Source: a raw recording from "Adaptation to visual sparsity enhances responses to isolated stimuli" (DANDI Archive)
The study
The authors image genetically targeted neurons of the motion-vision pathways in the optic lobe of living, head-fixed Drosophila viewing light and dark patterns. They ask whether these neurons adapt to stimulus sparsity, that is, whether contrast changes are rare and isolated or dense. The optic lobe is built of repeating columns, neighbouring columns serving neighbouring points of the visual field.

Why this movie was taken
It is one of many recordings covering several ON- and OFF-pathway cell types, and was not chosen for what it shows. Mi1 neurons (ON-pathway medulla cells) express GCaMP6f (brighter = more calcium) in a female, 2-7 days old. One two-photon plane. Top: fluorescence. Bottom: difference from each pixel's median in this clip (grey none, white brighter, black dimmer). The clip is one minute, starting 4.7 min into a 7 min recording: 195 frames, about 0.31 s apart, each averaging 4 raw frames (stated rate 13 frames/s; the file also carries a conflicting 3). Background subtracted, smoothed, fixed contrast; motion and bleaching not corrected for this clip. Stimulus identity and timing, and spatial scale, are not recorded. Speckle is photon noise; paired black and white edges may be tissue motion; faint stripes may be stray stimulus light. The view may be rotated or mirrored.

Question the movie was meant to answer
How does calcium in Mi1 neurons vary over time and across the field during visual stimulation?

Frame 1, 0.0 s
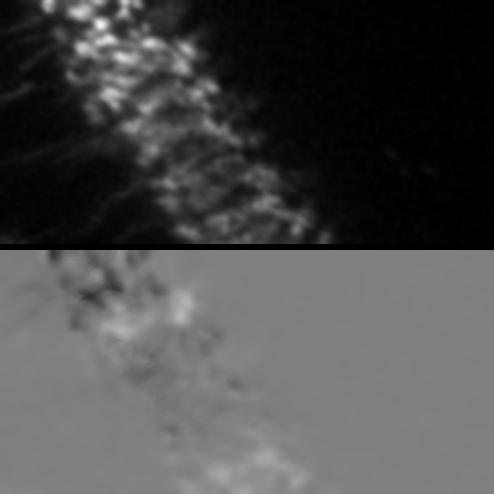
Mi1 neurons repeat once per column across the medulla, so a row of them samples neighbouring points of the fly's visual field. In other work, L1 releases glutamate, which inhibits Mi1; brightening silences L1 and so depolarises Mi1, raising its calcium. Mi1 then drives T4, the ON motion detector, through acetylcholine. The experiment asks whether these responses change in gain or timing when contrast changes are rare rather than dense.

Here the Mi1 arbors form a beaded band of neuropil crossed by many columns, and thin neurites enter along one side, probably cell-body fibres or connecting axons. The plane alone does not settle which medulla layers these are. Baseline brightness falls along the band, which could reflect indicator level or depth as well as calcium.

Activity is already uneven. Arbors on the far edge of the band and a second patch nearer the neurites both sit above their median, roughly in line across the band, as expected if one or a few adjacent columns are active along their length. Another group of columns at the dimmer end is also raised, while many arbors at the bright end are below median. This suggests local rather than field-wide drive, though one frame cannot link it to a stimulus, and some of the fine light-dark mottling may be tissue movement.

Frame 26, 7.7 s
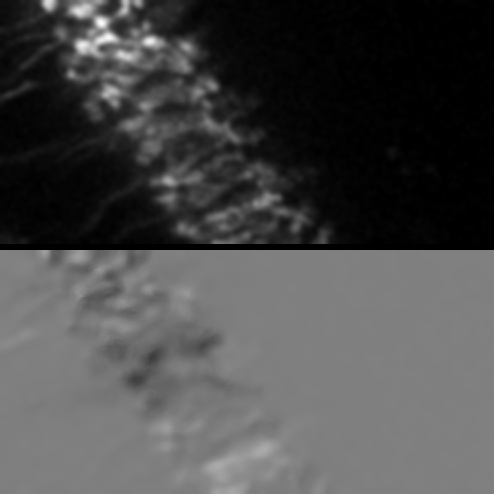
Mi1 calcium rises and falls by region within a second or two, with neighbouring columns changing together and distant groups often out of step. The two patches active at the start fade by about 2 s, as columns in the middle of the band fall below median; by 3.7 s the dip spans the bright end and middle while columns at the dimmer end stay raised. At 4.9 s the middle switches, within one frame, from about 20% below median to about 35% above, across the band's depth and with the neurite entering there, while the bright end stays low. It settles near median by 5.8 s and dips again from 6.8 to 7.7 s. The tissue shifts at about 5 s, so movement may exaggerate the rebound, but the broad dips are harder to explain that way.

This fits different parts of the visual field receiving light and dark at different times: brightening would relieve L1's inhibition of Mi1, and darkening would restore it. Without stimulus timing, that remains a guess. The dimmer end stays above median throughout, but it jumps to about 70% above within the first 0.3 s and then swings between about 20 and 70%, often within a second. Slow drift or bleaching cannot do that, so most of this elevation is probably real activity.

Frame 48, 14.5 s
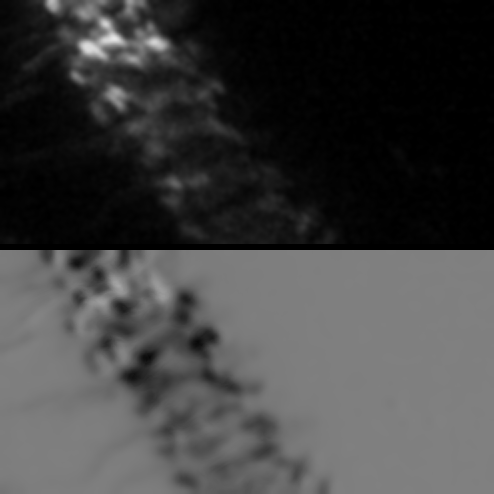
Mi1 calcium rises at the dimmer end, the rise extends along the row of columns, and then nearly the whole row falls together. At 8.0 s almost every column is at or below median, so the dimmer end has lost its early elevation. It is clearly raised again by 10.2 s while the rest stays low. By 11.1 s the rise includes the columns bordering the middle and a neurite entering on the dimmer side, which argues for real activity in those cells. The middle and its own neurite follow at 12.0 s, and the bright end is slightly above median by 12.3 s, so the rise takes about two seconds to cross the row. By 13.2 s both ends have fallen and the middle is close to median. A brightening that reached neighbouring points of the visual field in turn could produce this order, but that is a guess without the stimulus record.

From 13.8 to 14.5 s calcium drops almost everywhere, to about 45-65% below median outside the bright end, and the neurites dim too. The tissue slides slightly sideways as this happens, which makes light-dark pairs at the bright end. The same arbors remain recognisable, however, so much of the loss is probably a real, row-wide calcium fall. Darkening that restored L1's inhibition of all these Mi1 cells would fit, though again that is a guess.

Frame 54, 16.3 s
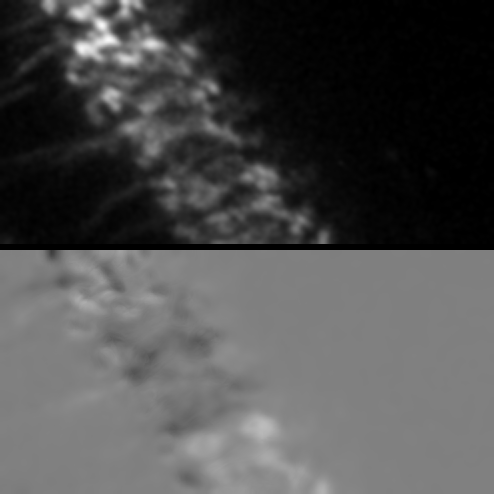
Mi1 calcium falls further across most of the imaged row of columns, stays low for over a second, then recovers region by region. By 15.1 s most columns outside the bright end are about 70-75% below median, and they hold there until 15.7 s. By 16.0 s the bright end and the outermost dimmer-end columns are already close to median, yet the middle columns are still dark across the band's depth. By 16.3 s the middle is back near median, the entering neurites are visible again, and arbors at the dimmer end rise above it.

The tissue stays displaced sideways during the low state and slides back as it ends, so movement contributes, most clearly to the bright end's light-dark pairs. It is unlikely to be the main cause. The same arbors stay recognisable as they dim, bright specks outside the band that do not follow Mi1 activity lose only about 15%, and a focus shift would not easily restore both ends before the middle.

Sustained darkening, with L1 inhibiting Mi1 through glutamate, followed by light reaching different parts of the visual field at different moments would fit, but that remains a guess without the stimulus record.

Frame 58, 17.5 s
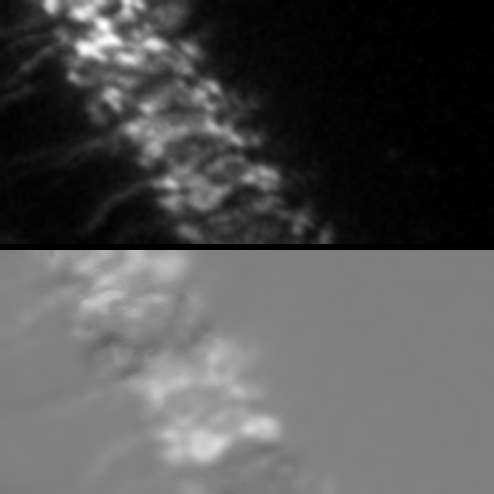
Mi1 calcium again rises first at the dimmer end and then in columns toward the middle, as it did from 9.8 to 12.3 s, while the dimmer end itself falls behind it. At 16.3 s the rise is confined to the dimmer end and its neighbours. By 16.9 s it reaches the middle, and by 17.2 s the neighbouring columns are brightest, in paired patches near the neurites and on the far edge, probably arbors at two depths of one or a few columns. A nearby neurite brightens too, so the signal is unlikely to be only shifted neuropil. By 17.5 s the outermost columns are at or slightly below median.

One narrow strip of columns across the band stays strongly dim at 16.9 s beside active neighbours, then largely recovers by 17.2 s. Such a sharp border suggests local input, perhaps a light-dark edge crossing the visual field, or surround inhibition. The bright end rises separately by 16.6 s, although movement contributes to its fine mottling.

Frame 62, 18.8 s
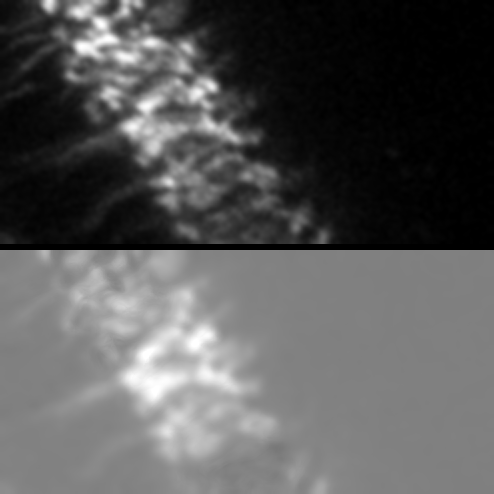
The Mi1 calcium rise spreads along the row of columns, out of the group nearer the dimmer end and into the middle, with both active together before the first lets go. At 17.5 s the first group is brightest. By 17.8 s a narrow strip of middle columns is raised across the band's depth, beside columns on its bright-end side that are still below median. Those follow, rising above median by 18.5 s and strongly by 18.8 s. The first group dips at 17.8 s, recovers at once, reaches its own peak of about twice its median at 18.5 s, and has faded to a moderate level by 18.8 s. Movement may explain the brief dip, but not the later peak.

The neurites change with their columns: the one entering the middle brightens by 18.8 s as the one nearer the dimmer end fades, which supports activity passing between cells.

The ordered spread favours a light edge or bar crossing the visual field, relieving L1's inhibition column by column, though this remains a guess without the stimulus record. The overlap suggests a broad bright region or renewed drive to the first group. GCaMP6f's slow decay could prolong a signal but would not make it climb again.

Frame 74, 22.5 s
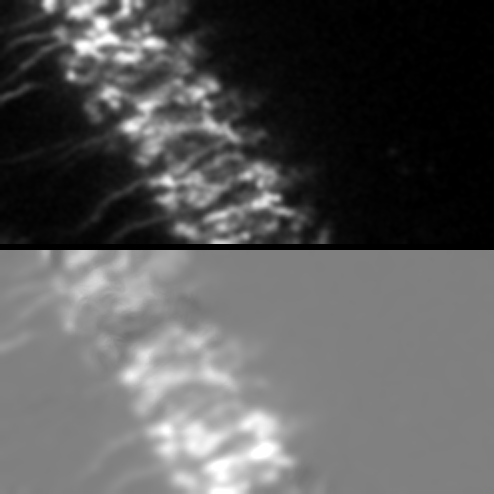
Mi1 calcium stops travelling as one ordered rise and becomes patchy, with separate groups of columns active over a mostly raised band. From 18.8 to 19.4 s the middle columns fade but stay above median as the dimmer end begins to rise, and by 20.6 s both groups are raised. At 21.2 s columns on the bright-end side of the middle strengthen, while a strip between the middle and the dimmer end drops to or slightly below median. The dimmer end weakens at 21.8 s, then becomes the most active group at 22.5 s, as columns between the bright end and the middle dip.

This weakens my earlier case for a single light edge crossing the visual field. Several bright and dark features, or repeated passes, would relieve and restore L1's inhibition of different columns independently, though that is a guess. Neurites sharpen by 22.5 s even where nearby arbors are dim, so a small focus shift probably contributes to the latest changes.

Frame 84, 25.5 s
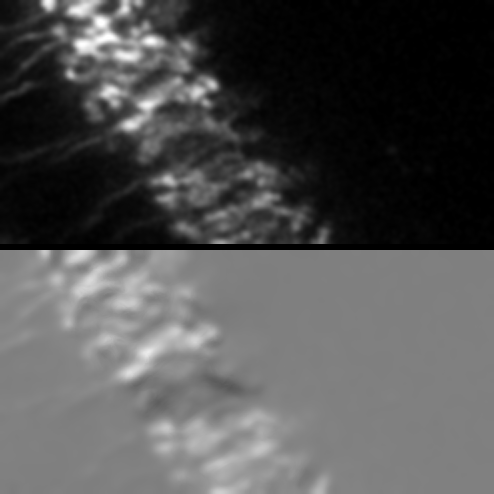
Mi1 calcium passes from one group of columns to its neighbours on the bright-end side, leaving a quiet strip behind. At 23.1 s the strip between the middle and the dimmer end is strongly raised across the band's depth, while its bright-end-side neighbours have dipped. The strip stays raised until 24.3 s, then fades, approaching median by 24.9 s and falling below it by 25.5 s, as those neighbours rise and stay raised from 24.6 s. The dimmer end is the most active part of the row, flaring at 22.8, 24.0 and 24.9 s to more than twice its median, then weakening without going dark.

The neurite entering beside the newly active columns brightens as the one nearer the dimmer end fades, as in the earlier handover. The tissue blurs from 23.4 to 24.6 s, probably through movement, but at 25.5 s the arbors are back in their 22.5 s positions, so the strip's loss is probably a real calcium fall.

Darkening in that part of the visual field, restoring L1's inhibition while its neighbours still receive light, could produce this sharp border. Surround inhibition from the active columns on either side could too.

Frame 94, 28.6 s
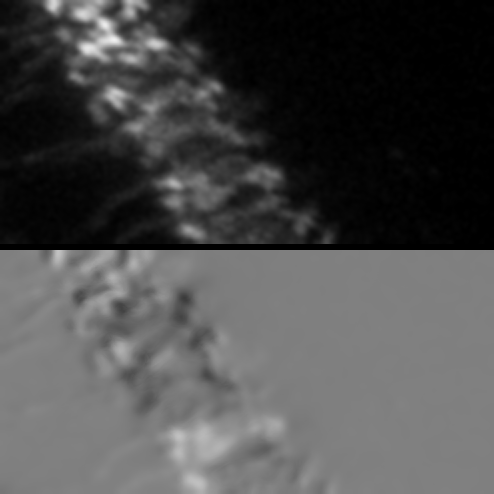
Mi1 calcium drains from the bright-end half of the row within about a second, and activity becomes confined to columns at the dimmer end. At 26.2 s the middle columns are still strongly raised, while the quiet strip beside them is already back near median. By 26.5 s the middle is fading as the strip rises modestly, and by 27.1 s both are close to median. The dimmer-end group weakens, then flares at 27.7 s together with the neurite entering beside it, which supports real activity in those cells. By 28.6 s its outer columns are near median, but those bordering the strip stay raised.

The strip's recovery while both neighbouring groups were still active weakens my suggestion that surround inhibition held it down. Light and dark reaching these points of the visual field separately fits better, though it remains a guess.

By 28.6 s the arbors have shifted and blurred, so the dark mottling in the bright-end half is probably partly movement.

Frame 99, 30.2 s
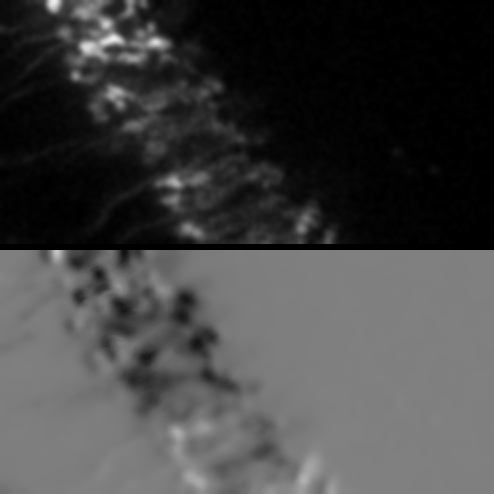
Mi1 calcium keeps falling across the bright-end half and middle, and the dimmer-end columns that were still active join the decline. The group bordering the strip fades from strongly to slightly raised between 28.6 and 29.5 s, mostly at its far edge and interior, leaving near-edge arbors and their neurite modestly above median. The middle columns are already low at 28.9 s, and the loss deepens through 30.2 s across much of the bright-end half as the neurite entering the middle fades.

I leaned too much on movement for the dark mottling at 28.6 s: the same arbors darken progressively while the tissue becomes sharp again, so much of it is probably a real calcium fall. The outermost far-edge patch, however, flickers with small shifts and is weak evidence of activation.

A decline lasting over a second is slower than GCaMP6f decay alone usually gives, so Mi1 calcium itself is probably still falling. Darkening that restores L1's inhibition, or fading of an earlier ON response, would fit; without stimulus timing, neither can be chosen.

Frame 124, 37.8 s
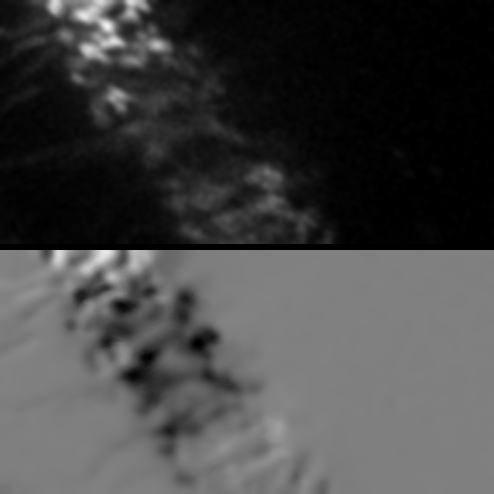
Most of the Mi1 row settles into a prolonged low-calcium state, deepest in the middle columns. These fall a little further, to about two thirds below median by 31.4 s, then stay in that range through 37.8 s. That is close to the floor reached at 15 s. Since the median includes earlier activity, this plateau may simply be rest, with L1's inhibition of Mi1 intact, rather than unusual suppression. Columns between the middle and the bright end are low as well; only the outermost bright-end columns stay near median.

The dimmer-end group is below median for most of this time but keeps fluctuating. It loses its remaining near-edge signal by 32.6 s, recovers partly at 33.8 s, falls to nearly half below median by 35.4 s, then recovers again at 36.6 s, mainly in interior and far-edge arbors that just reach or pass median. Near-edge arbors and their neurite stay low. A Mi1 response normally involves arbors at several depths, so this mismatch suggests different columns or a tilted focus shift. At the bright end, outermost arbors and nearby neurites brighten by 37.8 s, although displaced edges show that movement contributes.

Little drive to most of the row, with brief local light changes at its ends, would fit, but this remains a guess.

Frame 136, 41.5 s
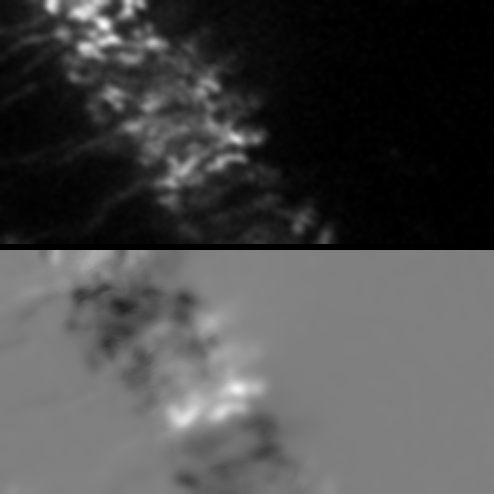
The middle Mi1 columns leave their low-calcium plateau as activity again spreads from the dimmer end. Calcium rises in the outermost dimmer-end columns at 39.1 s and across that group by 39.7 s, then falls back by 40.3 s while the arbors largely hold position. A second rise appears at 40.9 s closer to the middle. By 41.5 s it is strongest in a narrow strip bordering the middle, spanning near-edge and far-edge arbors, as expected of Mi1 cells active at several depths. Middle arbors return towards or above median as the dimmer end drops below it. The neurites entering both regions reappear, although sharper focus may help.

This recovery fits the plateau having been rest or reversible inhibition. The repeated order, also seen from 9.8 and 16.3 s, revives the idea of brightening that crosses the visual field, releasing neighbouring columns from L1's inhibition in turn. The collapse at 40.3 s, however, suggests two separate drives rather than one smooth sweep. Without stimulus timing, that is a guess.

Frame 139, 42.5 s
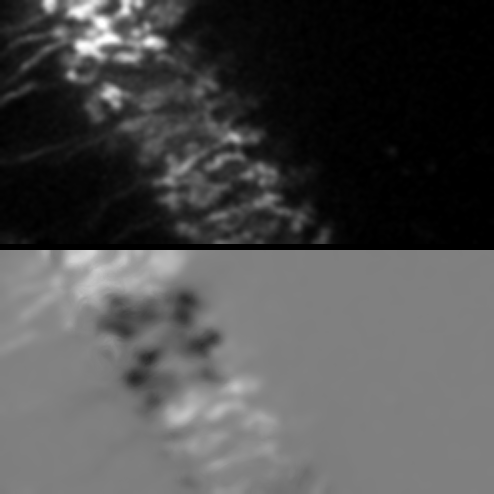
Mi1 activity divides into two groups, at opposite ends of the row, with middle columns that fall back between them. The strip bordering the middle stays raised through 42.2 s and weakens by 42.5 s, without yet drawing the middle up with it. Instead, the dimmer-end columns, well below median at 41.8 s, recover by 42.2 s and are modestly raised by 42.5 s, across much of the band's depth. At the bright end, arbors and their neurites also rise, to about a third above median in the outermost columns, although sharper focus at 42.5 s probably exaggerates this, as blur does the brief dip at 42.2 s.

The middle's departure from its plateau is only partial: it holds about 10% below median until 42.2 s, then drops to about a third below. That is still well above the plateau, where it sat about two thirds below. The retreat weakens the idea of a light edge sweeping the whole row, since activity now appears on the side the supposed sweep had left. Separate brightening at two parts of the visual field, with L1 again inhibiting the middle columns, would fit better, but remains a guess.

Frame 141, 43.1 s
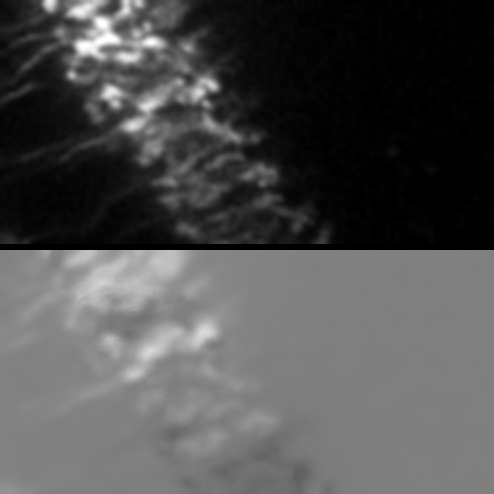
The middle Mi1 columns switch on abruptly, ending the mostly low-calcium state that has held since about 30 s. At 42.8 s their arbors are still strongly below median; by 43.1 s, one frame later, many of the same arbors are among the most raised, and the fluorescence of these columns has roughly doubled in 0.3 s. The active arbors run from the near edge through the interior to the far edge, and the neurite entering beside them brightens too, as expected if one or a few Mi1 cells depolarise along their length. The arbors sit where they did at 42.5 s, so movement is an unlikely cause.

This shows the low state was fully reversible. A sudden local brightening that silences L1 and lifts its inhibition would fit, and GCaMP6f can rise this fast.

The activity did not simply step across from the strip bordering the middle. By 42.8 s that strip had faded and the raised columns lay farther toward the dimmer end; by 43.1 s those fade too and the outermost dimmer-end columns are well below median. This argues against a smooth sweep.

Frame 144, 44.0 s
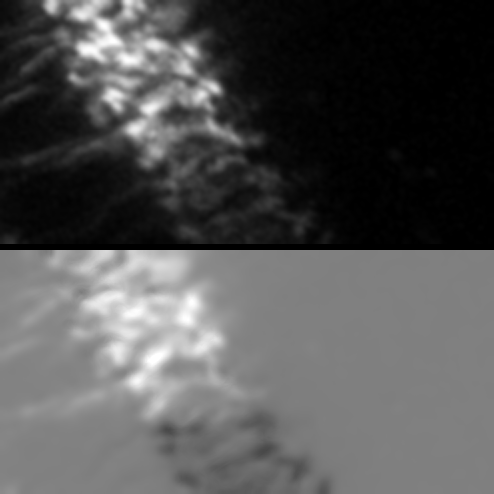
The Mi1 row splits into two opposed halves: calcium rises across the bright end and middle while it falls at the dimmer end. The middle cells that switched on at 43.1 s stay active across the band's depth, with their neurite. The dimmer-end group drops below median by 43.4 s and is darker by 43.7 s. The columns between the middle and the bright end, about at median at 43.1 s, recover gradually, then rise strongly by 44.0 s along with far-edge arbors. A small displacement at 44.0 s sharpens some edges, but raw fluorescence also climbs across many arbors, so this is probably real calcium entry.

Many columns brightening almost together suggests a broad light region, or several features, rather than a narrow bar. L1 would be silenced there while still inhibiting Mi1 at the dimmer end, though that is a guess. Columns on the dimmer side of the active middle strip dip at 43.7 s, then partly recover at 44.0 s, so the border between the halves is not fixed.

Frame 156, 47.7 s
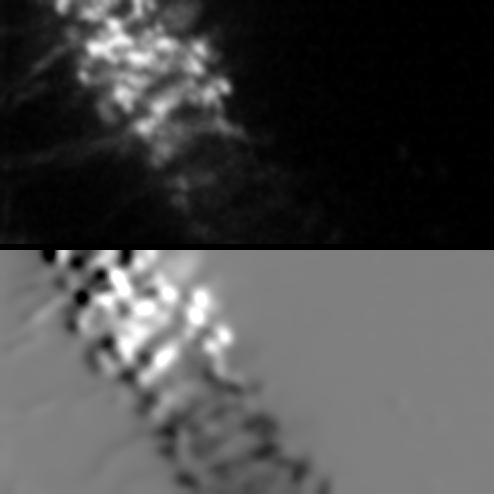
Mi1 calcium shifts back and forth between the middle and the columns beside the dimmer end while the bright end stays raised, then falls across the whole row. At 44.3 s the columns bordering the middle light up, and by 44.6 s much of the group that was dark at 44.0 s is raised across the band's depth, while part of the middle strip drops to about median; the outermost dimmer-end columns stay low. That group then fades, the middle strip recovers by 45.8 s, and by 46.5 s the middle and bright end are strongly active together, closely repeating the 44.0 s pattern. The neurite entering the middle stays bright throughout, so the columns it serves probably never switched off.

This repeat weakens my 44.0 s preference for one broad light region: a bright feature crossing these columns repeatedly, silencing L1 in turn, is plausible again. It remains a guess.

By 47.7 s every group has lost signal: the bright half and middle remain above median but much less so, the dimmer end is about 65-85% below, and the neurites fade. The tissue slides sideways, farther than at 15 s, which produces the bright end's light-dark pairs. Yet the dimmer group was already falling at 46.5 s, the arbors stay recognisable, and bright specks outside the band keep their brightness, so much of this row-wide fall is probably real.

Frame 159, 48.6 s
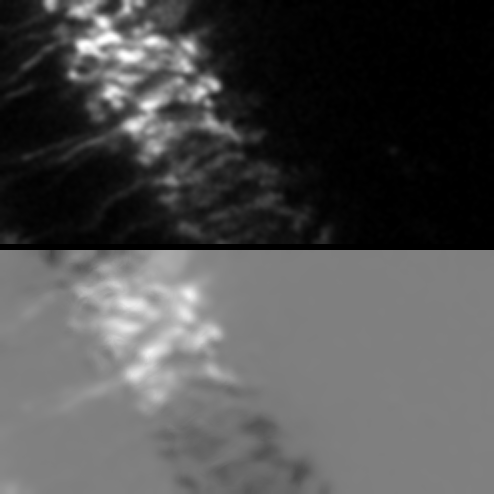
Mi1 calcium stays high across the middle and much of the bright-end half while the dimmer end stays low, so the split between the two halves outlasts the brief row-wide dip. From 48.0 to 48.6 s the tissue slides back and signal returns: the middle climbs from about 15% to 45% above median, with its neurite, and the dimmer end recovers from about 70-85% below median to about 30-55% below, as its neurites reappear. The bright end's light-dark pairs mostly disappear, leaving a more even rise across the band's depth.

Columns just on the dimmer side of the middle strip change most, from nearly half below median at 48.0 s to slightly above by 48.6 s. Refocusing may help, but the same arbors were recognisable while displaced, so part of this recovery is probably calcium returning. That it coincides with the tissue settling leaves open whether the fly's movement and the dip share a cause.

The active half has been raised in every frame since 46.5 s, even through the dip, which GCaMP6f decay alone would probably not sustain. Prolonged or repeated brightening, keeping L1's inhibition low there, would fit, but is a guess.

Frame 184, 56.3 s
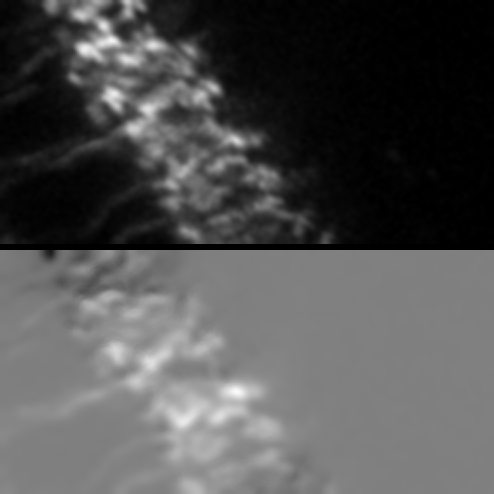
The dimmer-end Mi1 columns switch on after the row has held its split for more than six seconds. From 48.6 to 55.1 s the middle and much of the bright-end half stay above median, with the middle neurite, while the dimmer end mostly stays low apart from a brief rise of its outermost columns to near median at 52.6 s. The strip bordering the middle stays modestly raised until about 52 s, dips at 52.3 s, and is clearly raised again by 55.4 s. By 56.3 s activity has spread from it into the dimmer-end group, across the band's depth, and the neurites beside it rise too. The arbors largely keep their positions, so this is probably real calcium entry. The outermost far-edge columns lag near or below median.

The bright-end half fades but mostly remains raised, so activity is not simply exchanged; its outermost columns sink from about 20% above median to slightly below, with some movement in their mottling.

Such a long plateau exceeds GCaMP6f decay. In other work, Mi1 calcium responds to a full-field light flash with a transient that settles to a sustained plateau (PMC13211874), so maintained light is a plausible cause, as is repeated drive. Brightening then reaching the dimmer end's visual field, silencing L1 there, is a guess.

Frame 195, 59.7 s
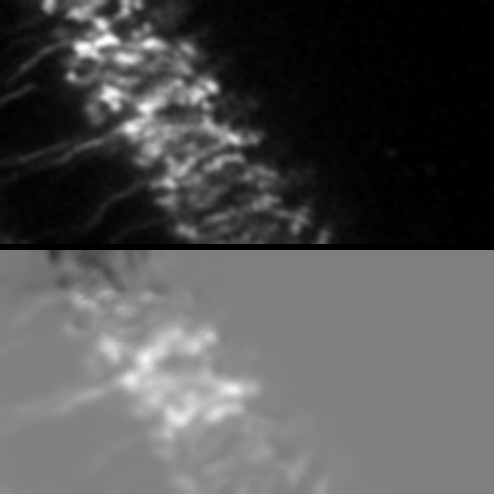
Mi1 calcium peaks first in the dimmer-end group and then in the middle columns and the group bordering them, and contracts to that block as both ends of the row drop out. The dimmer-end group nearest the block climbs to almost twice its median at 56.6 s; the block is brightest at 56.9 s, across the band's depth and with its neurite. The dimmer end then falls from its outermost far-edge columns inward, and most of it is at or below median by 57.8 s. The tissue is sharper then, so defocus is an unlikely cause. These columns recover to slightly above median by 59.7 s, so the switch-on I described at 56.3 s lasted only in the group bordering the middle.

The bright-end half, still partly raised at 57.8 s, is mostly near median by 59.1 s, with its outermost columns lower; displaced edges at 58.5 s mean movement blurs that timing.

The block fades somewhat after its peak but stays active for about three seconds, again suggesting sustained or repeated drive. The falling edge moves from the dimmer end toward the middle, as a passing light region would produce. Light that then stays on that part of the visual field, keeping L1 quiet there while L1 inhibits Mi1 at the ends, would fit, but is a guess.

